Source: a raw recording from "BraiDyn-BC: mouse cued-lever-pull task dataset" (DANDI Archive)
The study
A shared dataset pairing wide-field calcium imaging of mouse dorsal cortex with behavioural measurements. Over 15 sessions, 25 water-restricted, head-fixed mice learned to pull a lever with the right forelimb within 1 s of a tone and hold it for water.

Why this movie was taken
It is one routine excerpt, not chosen for what it shows: female VG1-GC#130 (VGluT1-Cre::Ai162, 208 days old), awake, training day 11. GCaMP6s in excitatory neurons reports population calcium, imaged through intact skull. Left panel: blue-excited fluorescence, fixed contrast. Right panel: blue minus violet dF/F against each pixel's 25th percentile in the clip, -6.1% (black) to +25.0% (white); some blood-flow signal remains on vessels. Olfactory bulbs top, visual cortex bottom, left hemisphere left. The clip runs 0-59.4 s; 9 raw frames are averaged per frame (about 0.3 s), blurring faster events. No scale recorded. Tones: 3.9 and 39.3 s (missed); 15.3, 29.0 and 55.4 s (successful pulls). Water: 16.0, 29.2, 56.3 s. Pull bouts: 6.0-6.7, 10.0-11.9, 16.0-19.3, 21.7-25.4, 29.2-31.8, 35.2-35.9, 41.3-42.9, 44.0-44.4, 46.0-46.7, 49.2-51.7, 56.2-58.1 s. Lick contacts accompany many bouts, and also occur at 2.1-3.5 and 36.9-37.8 s.

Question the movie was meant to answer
How does activity across the dorsal cortex relate to tones, lever pulls, licking, water and body movement?

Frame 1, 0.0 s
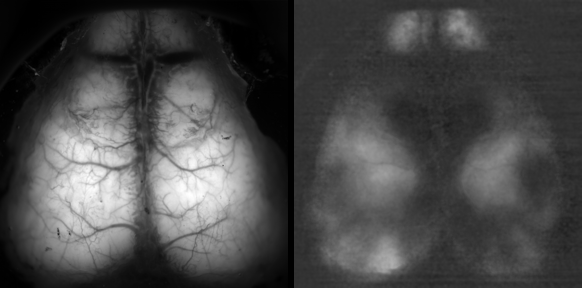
The excitatory neurons of this mouse's dorsal cortex are active in a regional pattern before any tone, lever pull or recorded lick. GCaMP6s in VGluT1 cells binds the calcium that enters during spiking and synaptic input, so each pixel pools many cell bodies and their neuropil, with slow decay outlasting the spikes. From front to back the view takes in the olfactory bulbs, frontal motor areas, somatosensory cortex, midline retrosplenial cortex and visual cortex, linked by callosal and thalamic loops. The task should engage auditory input (mostly at or beyond the lateral edge), left motor and forelimb sensory cortex for the right-limb pull, and orofacial areas for licking.

At this moment, calcium is raised in both hemispheres across central somatosensory cortex, probably the limb and trunk maps, with a darker lateral zone that may be barrel cortex. This near-symmetry suggests shared bilateral drive, perhaps from a posture change or unlogged limb movement, or spontaneous activity. Medial frontal and retrosplenial cortex sit near their clip baseline. A patch in left posterior visual cortex is stronger than its counterpart on the right, so visual areas are not fully coupled. Both bulbs are also active, plausibly mitral and tufted cells driven by sniffing, though breathing was not given.

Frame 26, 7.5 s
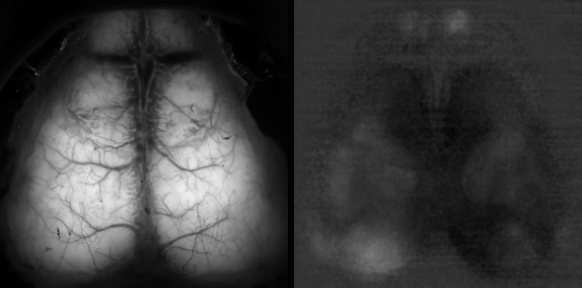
The dorsal cortex moves in and out of a brain-wide active state as the mouse moves. The opening limb and bulb activity decays to a lull by 1.5 s. Excitatory neurons of frontal motor cortex and the lateral somatosensory margins then jump together on both sides at 1.8 s, by about 16 percentage points in frontal cortex within one averaged frame, and peak by 2.1 s. Licks are logged only from 2.1 s, so the surge begins just before tongue contact and fits lick preparation or onset, with arousal possible. By 3.6 s frontal activity has waned while the limb and trunk maps and both bulbs are raised, perhaps reflecting body movement, which the load sensor reports as high over 2-4 s, and sniffing.

After the missed tone, at 5.1 s, frontolateral cortex lies below baseline; no sustained response is seen, though a brief one could be missed. This may be suppression, or blood-volume residue after the earlier activation.

Limb-map activity returns by 5.4-5.7 s, before the short pull at 6.0 s, which brings a weaker, nearly symmetrical rise rather than a left forelimb focus, suggesting shared movement or arousal signals outweigh limb-specific drive. By 7.5 s most of this has subsided. The left visual patch persists, but both visual cortices were active at 5.1 and 6.3 s, so its asymmetry is intermittent.

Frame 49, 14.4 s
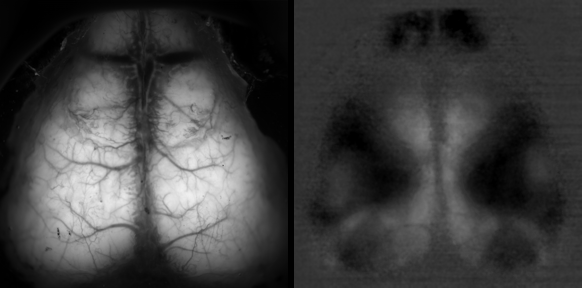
The cortex alternates between two opposed network patterns, so quiet is not simply a lull, which corrects my earlier picture of a brain-wide state rising and falling. Between pulls, at 8.7 s, medial frontal (secondary motor and cingulate) and retrosplenial neurons are active together while the limb maps and bulbs are low. The load sensor averages only about 0.2-0.3 of its session mean over 8-10 and 12-14 s, so the mouse is nearly still when this pattern appears. In awake rats, cingulate and retrosplenial cortex belong to a default-mode-like network (PMC3220684), which this midline set resembles. Visual cortex joins at 9.9 s, more on the right, reversing the earlier left bias.

During the 10.0-11.9 s pull bout, calcium switches to frontolateral motor, somatosensory and visual cortex on both sides by 10.8 s. By 12.0 s frontal activity has faded while limb maps and bulbs stay high, perhaps from limb feedback and sniffing. Again, no left forelimb focus stands out.

By 13.2 s most cortex is low, probably from reduced drive plus some blood-volume residue. The midline pattern returns at 14.4 s, before the tone, with rims around both visual areas, perhaps higher visual areas.

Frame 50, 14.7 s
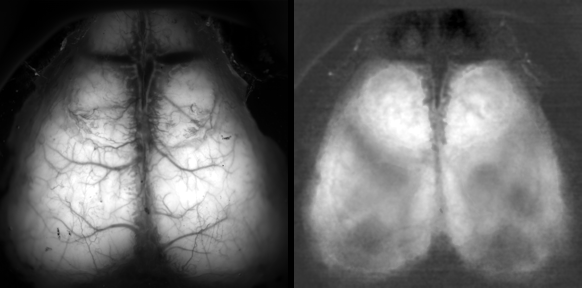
Excitatory neurons across almost the whole dorsal cortex are recruited together within about 0.3 s. Calcium rises most in frontal motor cortex, where both hemispheres approach the top of the scale, while the previously low limb maps, lateral somatosensory cortex and visual areas also climb. Retrosplenial cortex stays stronger than its neighbours, so this surge adds to the midline pattern, and my "two opposed networks" was too strict.

The speed and regional pattern favour synchronous neuronal calcium entry over blood flow, although faint glow beyond the brain suggests some scattered or shared signal. The bulbs stay mostly low, so this is not a uniform brightness change or an obvious sniffing response.

The surge precedes the 15.3 s tone and the later pull and water, so it cannot be a response to them unless the clocks are offset. Licking, however, is logged from 14.9 s, within the time this averaged frame covers. As at 1.8 s, a frontal surge therefore coincides with or just precedes the start of licking, so lick preparation or onset is the likeliest link, with arousal or anticipation possible. Callosal, thalamic or neuromodulatory coupling could explain its near-symmetry.

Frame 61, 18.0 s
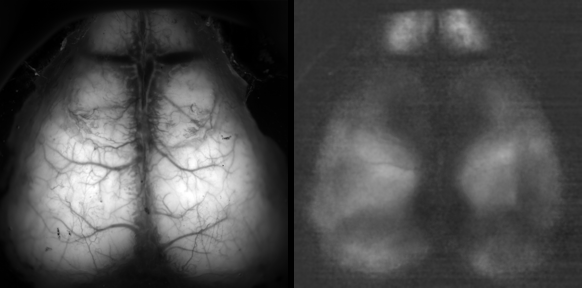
The cortex moves from the brief frontal surge into a pull-and-reward pattern, and the left hemisphere now shows the forelimb focus missing from earlier bouts. By 15.3 s, around the tone, medial frontal and retrosplenial calcium has roughly halved, but lateral, visual and limb areas on both sides stay strong, so the wide activation hands over rather than collapsing. Excitatory cells in the probable left forelimb territory are already more active than those on the right at 15.3 s, before the pull logged at 16.0 s, and they peak at 16.2 s. This fits drive to, and touch or joint feedback from, a right limb that moves before the lever registers a pull; licking is logged from 14.9 to 17.3 s and may contribute, but would not by itself favour the left. The asymmetry is mostly gone by 16.8 s although the bout continues to 19.3 s, so it may mark reach and pull onset more than holding.

Limb maps on both sides remain raised at 18.0 s while medial frontal and retrosplenial cortex fall low, partly restoring the opposition I had doubted. The bulbs switch on by 15.9 s and are active again at 18.0 s, perhaps through sniffing around reward. The abrupt signals along the midline sinus and its veins at 15.0 and 16.2 s are probably vascular, not neuronal calcium.

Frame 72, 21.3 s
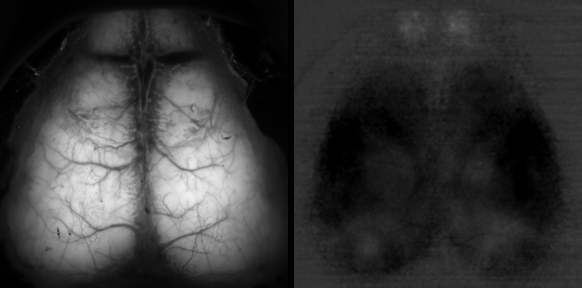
Sensorimotor drive continues to the end of the rewarded bout, then the cortex falls into a low state, as it did by 13.2 s. Frontolateral and lateral somatosensory neurons become more active by 18.6-19.2 s while visual cortex drops; licks are logged at 18.5-19.3 s, so orofacial drive is a likely part of this. The probable left forelimb focus returns at 19.2 s, just before the bout ends, and lasts to 19.8 s, so my earlier link to pull onset was too narrow; release or regripping may also drive it.

Limb maps stay raised at 20.1 s, perhaps from slow GCaMP6s decay and the last of the movement, which the load sensor shows falling from well above average over 18-20 s to 0.3 of average over 20-22 s. Most of the cortex collapses by 20.7 s. The left visual patch and a small right lateral focus, possibly whisker cortex, outlast it, so local inputs persist. Bulb activity fades last, almost gone by 21.3 s, perhaps as sniffing eases.

The lateral areas then fall deepest, where withdrawn drive, inhibition and uncorrected blood volume could combine. The midline network has not clearly returned, and no rise yet precedes the 21.7 s pull.

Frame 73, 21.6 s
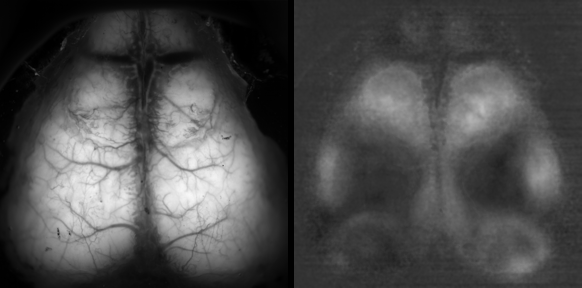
Excitatory neurons in frontal motor cortex and a lateral zone of each hemisphere switch from low to strongly active within one averaged frame. The lateral zones, among the deepest lows at 21.3 s, gain as much as frontal cortex, about 15 percentage points, so the cortex was not refractory. Such a fast regional reversal favours synchronous calcium entry over blood flow.

The frame may overlap the start of both the pull and the licking, logged from 21.7 s, so preparation and execution cannot be separated. Limb and trunk maps stay low and no left forelimb focus appears, so this looks less like limb feedback than shared motor or arousal drive. As at 1.8 and 14.7 s, the surge sits at the start of a lick bout, so orofacial drive is a leading candidate. The lateral zones may be whisker or orofacial somatosensory cortex, or border auditory areas, though no tone is logged here.

Retrosplenial cortex and the visual-area rims rise modestly, with a stronger right posterior patch, recalling the 14.7 s surge without its limb-map recruitment. The bulbs stay near baseline, unchanged from 21.3 s, so the surge does not involve them.

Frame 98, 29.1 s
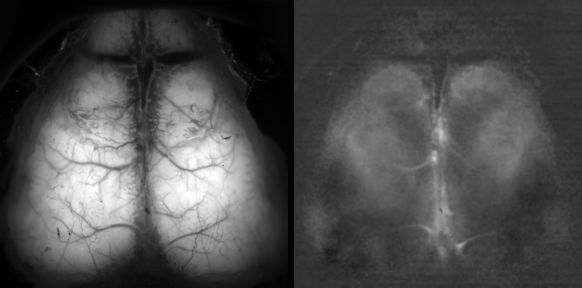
The cortex runs through a fuller movement cycle: frontal drive gives way to sustained sensorimotor activity, then a deep low, then re-engagement. By 22.8 s the limb maps, low at 21.6 s, have joined the frontolateral and lateral zones on both sides, while medial frontal and retrosplenial cortex fall. This order fits motor or arousal drive followed by limb feedback, and it lasts through the long bout of pulling and licking.

The bulbs return by 22.8 s and outlast the pull; at 26.7 s they, visual cortex and posterolateral patches, perhaps whisker-related, remain active after frontal cortex has quietened, so sniffing or whisking may continue. By 27.9 s nearly all cortex is low. A brief midline-and-lateral pattern at 28.5 s, with the limb maps still low, has faded by 28.8 s, before the tone.

At 29.1 s both frontolateral and limb territories are raised without a clear left forelimb focus. Tone, lick onset, pull and water fall within about 0.2 s, so their contributions cannot be separated. The bulbs remain low. The sinus and its veins stand out again, as at 15.0, 16.2 and 21.9 s, each time during licking, strengthening a vascular explanation tied to licking or straining.

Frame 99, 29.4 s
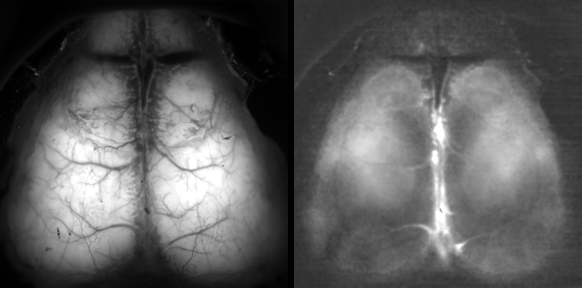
Excitatory neurons in the limb maps are recruited strongly just after the rewarded pull begins, and a left-weighted focus now emerges. Calcium climbs on both sides, but the probable left forelimb territory becomes brighter and more compact than its broader counterpart on the right. This fits motor drive and sensory feedback from the right limb on top of shared movement drive, as near the 16.0 s pull; the focus I did not find at 29.1 s was apparently just developing. Water arrives with this pull and licking is already logged, so reward or licking may contribute.

Medial frontal cortex beside the midline stays comparatively low, while visual cortex rises only modestly, so recruitment is regional. The bulbs stay low, unlike at 15.9 s, so sniffing does not reliably accompany reward onset.

The sinus surges most, but its veins do not brighten equally. The brain shows no measurable sideways shift, so this is probably venous filling, perhaps from straining or licking, and not neuronal calcium; it may contaminate the adjacent retrosplenial signal.

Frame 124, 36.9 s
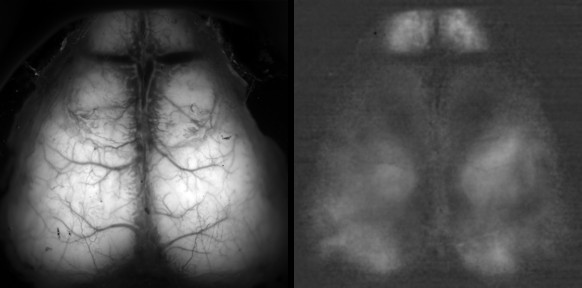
The cortex stays in a limb-centred state after the reward instead of collapsing as it did after the last two long bouts, and the mouse also stays active: licking is logged until 34.8 s and the load sensor reads about 1.5-1.6 times its average over 30-36 s. The left forelimb focus is strongest at about 30.0-30.3 s. By 31.8 s frontolateral drive has waned, while excitatory cells in both limb maps and small lateral foci, perhaps orofacial or whisker cortex, stay active. A left forelimb-like focus is clear at 33.0 s, after the pull but during licking and body movement, so it probably reports right-limb movement or touch generally, including regripping or posture change. The short pull near 35.7 s recruits both sensorimotor regions without it.

The bulbs switch on by 30.3 s and stay high, reaching their strongest signal of the clip so far at 36.0-36.3 s, so sniffing may have followed this reward with a delay. The sinus and veins flare again at 34.5 s outside any pull but during licking, and not at 35.7 s when no licks are logged.

By 36.9 s limb activity has faded, more on the left, while both posterior visual patches, brightest at 36.6 s, outlast it. Frontal motor cortex remains low as licking begins, unlike at 1.8 s, though this frame may be too early to judge.

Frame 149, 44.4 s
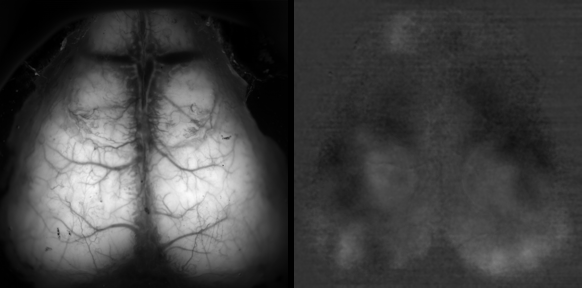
The cortex runs through another full cycle, this time starting with licking instead of a pull. From 37.2 to 38.1 s, during and just after the logged licks, excitatory neurons across somatosensory, lateral and visual cortex are strongly active, with left visual cortex strongest. Frontal cortex has risen less, so the frontal surge seen at some lick onsets is not a fixed licking signature; whisking or body movement may contribute.

Most cortex is low by 39.3 s, so a deep low needs no preceding pull. The missed tone arrives in this state, but the 29.0 s tone also followed a low, so low activity alone does not explain the miss. From 39.9 s medial frontal, retrosplenial and lateral cortex become active, medial frontal most at 40.2 s, while limb and visual areas stay low, reviving the opposition between networks; only the medial frontal part persists at 40.8 s. This begins about 0.6 s after the missed tone, but similar patterns at 8.7 and 28.5 s had no tone before them, so it need not be a response.

The next pull reverses this by 42.0 s, with near-symmetrical frontolateral and limb-map drive. Limb maps and bulbs outlast frontal activity at 43.2 s, and the bulbs are silent by 43.8 s. The short pull ending at 44.4 s brings only a weak left limb-map edge, probably forelimb-related, with small posterior visual patches, larger on the right.

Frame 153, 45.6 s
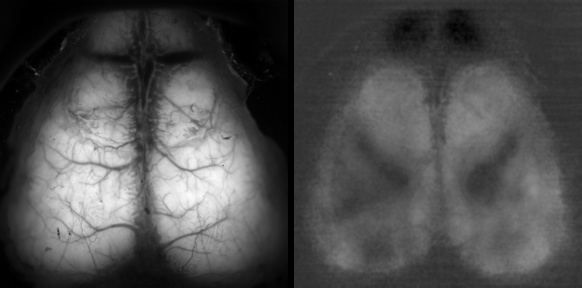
Excitatory neurons across most of the dorsal cortex switch together from a deep low to moderate activity, shortly before the pull and licks logged at 46.0 s. After the previous pull, frontolateral and lateral somatosensory cortex fall first, by 44.7 s; the limb maps and bulbs follow by 45.3 s, while retrosplenial cortex stays slightly higher. By 45.6 s, frontal motor, retrosplenial and lateral cortex and the visual-area rims have all risen within about one averaged frame.

The limb maps remain relatively low islands on both sides, with no left forelimb focus, so this is unlikely to be feedback from a moving limb. The surge resembles 21.6 s, where pull execution could not be excluded; its lead here favours pull or lick preparation or an arousal burst. The load sensor averages only 0.2 of its session mean over 44-46 s, so a large unlogged body movement is unlikely. Shared thalamic or neuromodulatory input may synchronise the hemispheres.

The midline sinus stays darker than neighbouring cortex and the bulbs stay low, arguing against a venous flare or uniform brightening. Bulb activity was also low in the 14.7 and 21.6 s surges, so sniffing does not appear to drive them.

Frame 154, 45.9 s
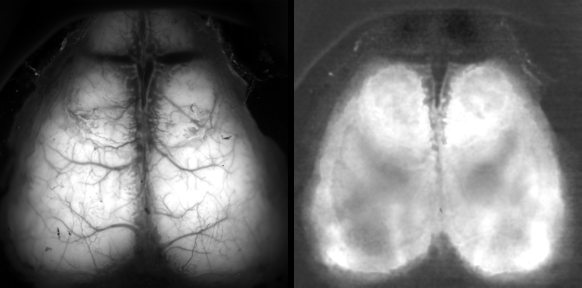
The surge begun at 45.6 s grows into one of the strongest, most widespread activations so far. Excitatory neurons in medial frontal cortex, probably secondary motor, and in the posterolateral visual rims of both hemispheres reach or approach the top of the scale, which may hide their true peak. Part of this climb may be GCaMP6s still responding to spikes fired earlier.

The limb maps and visual cores also rise but remain relative lows, so the burst keeps its regional pattern as it grows. Shared thalamic or neuromodulatory drive probably adds to regional inputs, although scattered light from bright neighbours could fill in the lows.

The averaged frame may overlap the pull and licks logged from 46.0 s, but no left forelimb focus appears. The growth began before both, which still favours preparation or arousal over limb feedback. The bulbs stay low, and the sinus brightens no more than the cortex beside it, again arguing against sniffing or venous filling as the main cause.

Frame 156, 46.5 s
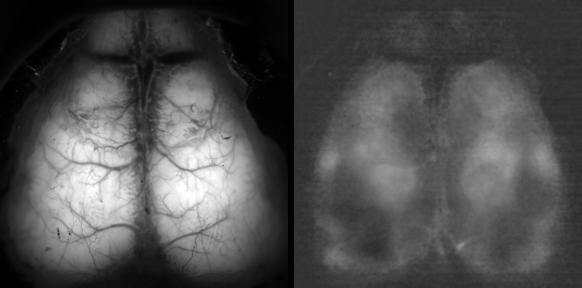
Cortical activity shifts from the widespread burst to the limb-centred pattern seen in earlier bouts. Within about 0.3 s excitatory cells in medial frontal, retrosplenial and lateral visual-rim cortex lose about half their calcium signal, and more by the next frame. By 46.5 s these areas lie below the limb maps, which change much less. The limb maps now stand out mainly because their neighbours have fallen, probably sustained by movement drive and feedback during the 46.0-46.7 s pull. Near-symmetry and the lack of a distinct left forelimb focus favour shared body movement. Paired lateral foci, perhaps orofacial or whisker cortex, fit the licks logged at 46.0-46.5 s, and slight bulb activation may reflect sniffing.

The burst peaks around pull and lick onset and fades during them, so it fits preparation or arousal better than holding. Its collapse looks fast for GCaMP6s, so shared movement or blood signal may contribute. Epileptiform events reported in some other GCaMP6 lines are also large, brief, bilateral and strongest in frontal and somatosensory cortex, usually with little visual involvement (PMC5604087). The strong visual-rim recruitment and the timing at lick onset argue against them here, but only electrical recordings could exclude them.

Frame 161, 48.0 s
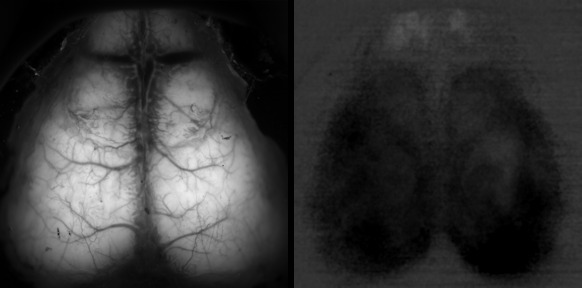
The cortex passes through a brief limb-centred phase and then sinks into one of its deepest lows so far. By 46.8 s excitatory cells in the right limb map gain about two percentage points of calcium while the left map holds steady, so the right map, at least, does not stand out only because its neighbours fell. The right bias persists at 47.1 s, after the pull, and probably reflects left-limb or postural movement rather than the pulling right forelimb.

Activity then withdraws in order: medial frontal cortex first, lateral somatosensory zones by 47.4 s, and the limb maps by 47.7 s. At 48.0 s only a faint right limb-map edge remains, while posterior visual cortex is lowest. Lost drive and inhibition probably contribute; blood volume rising a second or two after the burst could deepen the low, since the violet correction may be incomplete.

The bulbs switch on by 46.8 s, peak around 47.1-47.4 s and fade last, consistent with a separate sniffing-related drive and against uniform dimming.

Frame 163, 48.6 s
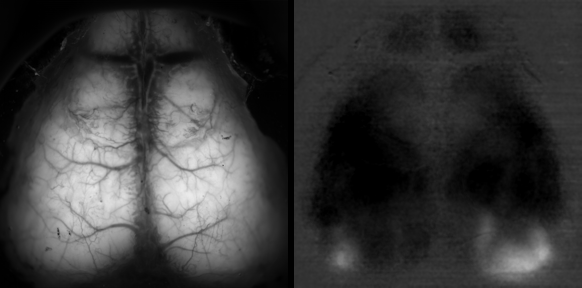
Excitatory neurons in visual cortex activate locally while sensorimotor cortex sinks further, so the low after the burst is no longer shared. Posterior visual cortex, lowest at 48.0 s, begins to rise posterolaterally on both sides by 48.3 s. By 48.6 s the right side forms a strong arc along the medial, posterior and lateral margins of the visual territory, while the left has only a small posterolateral patch. The arc may mark part of V1 plus higher visual areas, but no area map is given.

Such a quick, regional reversal favours calcium entry over blood-volume recovery and shows that the visual low was not refractory. No tone or pull is logged here, so eye movement, an uncontrolled visual input or spontaneous visual-network activity are possible. The right bias recalls 9.9 s and suggests partly independent hemispheric drive.

Limb maps and lateral somatosensory zones keep falling, including the last right limb-map edge. Bulb activity is gone by 48.3 s and below baseline at 48.6 s, perhaps as sniffing eases.

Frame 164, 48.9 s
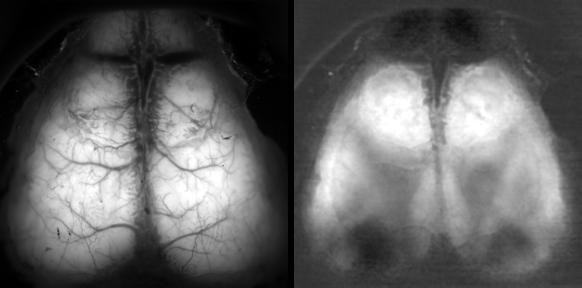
Excitatory neurons in frontal motor cortex of both hemispheres jump from a deep low to the top of the scale within about 0.3 s, while the lateral somatosensory margins and paired retrosplenial strips rise less. The limb maps climb above their lows but stay the weaker islands, with no left forelimb focus. This repeats the 45.6 s pattern, again just before a logged pull and lick onset (both 49.2 s), so preparation or an arousal burst fits better than limb feedback. The averaged frame may reach their onset, however. Interictal-like activity cannot be excluded, but the repeated pairing of such surges with the start of licking makes it less likely.

The posterior visual patches weaken by about a third as the front activates, leaving both visual cores low, unlike the posterior rim recruitment at 45.9 s. Visual rims also stood out just before the 14.7 s surge, so posterior activity may sometimes precede a burst, and the 48.6 s event may not have been purely local. The bulbs stay low and the sinus brightens no more than the cortex beside it, against sniffing or venous filling as the main cause.

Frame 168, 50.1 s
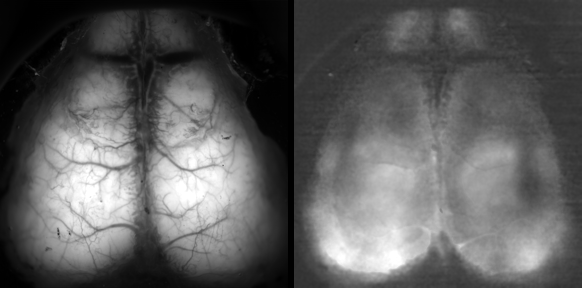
The cortex hands activity backward from the frontal burst to the limb maps and then to visual cortex as the long pull gets under way. Frontal excitatory cells have already lost about a third of their signal by 49.2 s, around pull and lick onset, so the burst again precedes holding. By 49.5 s limb maps emerge on both sides, and by 49.8 s they are stronger, with a sharp anterior band on the right that may be forelimb cortex. The left, contralateral to the pulling limb, is more diffuse, so left-limb bracing or posture probably contributes.

Visual cortex, close to baseline and well below its neighbours at 49.2 s, rises from its posterior margin and is strongest at 50.1 s, now on the left. This reverses the bias at 48.6 s. The load sensor climbs from 0.4 of average over 48-50 s to 2.0 over 50-52 s, so vigorous body movement with arousal is a likely driver, though eye movement could contribute. A right lateral patch, perhaps barrel cortex, stays low, through local inhibition or residual blood signal.

The bulbs switch on at 49.8 s and strengthen, repeating the delayed, sniffing-like phase after the 45.9 s burst. The sinus and veins brighten at 49.8 s, during licking, probably from venous filling.

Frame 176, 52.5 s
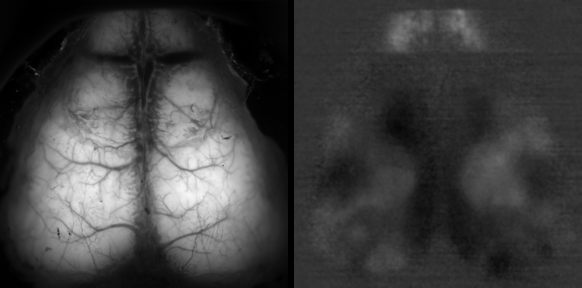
The cortex passes from a limb-and-visual pattern to a lateral sensorimotor phase, then shuts down as the pull ends at 51.7 s. The left forelimb territory, diffuse at 50.1 s, sharpens into a focus by 50.4-51.0 s, matching the band on the right; this fits both forelimbs being engaged, the right pulling and the left perhaps bracing.

By 51.3 s excitatory cells along the frontolateral and lateral somatosensory margins activate on both sides while medial frontal cortex stays low and left-biased visual activity wanes. A similar lateral rise preceded the 19.3 s release. Licks were logged then, but here the last lick is at 51.2 s, just as the rise appears, so lever release or facial movement may drive it as well as licking.

Activity falls through 52.2 s, and by 52.5 s the right limb map outlasts the left, perhaps through continuing postural or left-limb movement. The low in probable barrel cortex is now bilateral, so it is not a right-sided peculiarity; inhibition or residual blood signal remains possible. The bulbs stay active, again outlasting cortex, as continued sniffing might.

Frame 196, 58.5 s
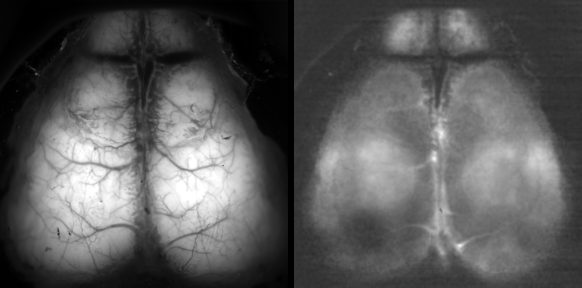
The cortex moves from a deep low through a successful trial into limb-centred activity that outlasts the pull. After the low at 53.1 s, medial frontal and lateral somatosensory cortex rise modestly on both sides, reaching about 6% at 54.3 s, with no pull, lick or tone logged. By 54.6 s the limb maps, visual cortex and bulbs are low while medial frontal cortex is slightly raised, and this persists around the 55.4 s tone. A similar low surrounded the missed 39.3 s tone, so this state does not settle whether the mouse responds.

By 56.4 s, after pull onset and water, calcium is raised about equally in both hemispheres, and a modest left forelimb bias fitting right-limb drive appears only at 56.7 s. By 57.6 s both limb maps stand out; at 58.5 s they and the lateral, perhaps orofacial, zones are stronger although the pull has ended, probably through the licking that continues or through posture. Left visual cortex stays comparatively low.

The bulbs are still low at 56.4 s and high by 57.6 s, fitting delayed sniffing. Sinus and veins flare at 56.4 s, weaken, then return after release while licking goes on, favouring venous filling tied to licking or straining over lever holding. Faint structure outside the brain suggests shared light inflates the broad rise.

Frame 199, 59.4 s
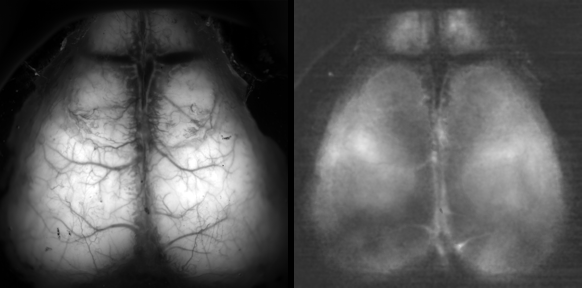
Excitatory neurons of the limb maps stay active more than a second after the pull ends at 58.1 s, and their drive narrows toward the left forelimb territory. Its anterior part sharpens steadily from 58.8 s into a compact focus by 59.4 s, while the rest of the left limb map fades slightly. No pull is logged, but licking continues to the end and the load sensor reads 1.4 times its average over 58-60 s, so this probably reports right-limb touch, regripping or repositioning in a mouse that is still moving and licking, as at 33.0 s. On the right, the lateral focus, perhaps orofacial or whisker cortex, weakens and a thinner anterior limb-map band emerges, so the other forelimb may be moving too.

Right posterior visual cortex stays moderately raised, and the left visual low becomes shallower. The bulbs stay active, as continued sniffing might explain. The sinus and veins lose about half their signal by 58.8 s and partly regain it by 59.4 s without matching retrosplenial changes; this favours brief venous pressure transients over the slow filling expected from blood flow. No post-pull low has begun when the clip ends.

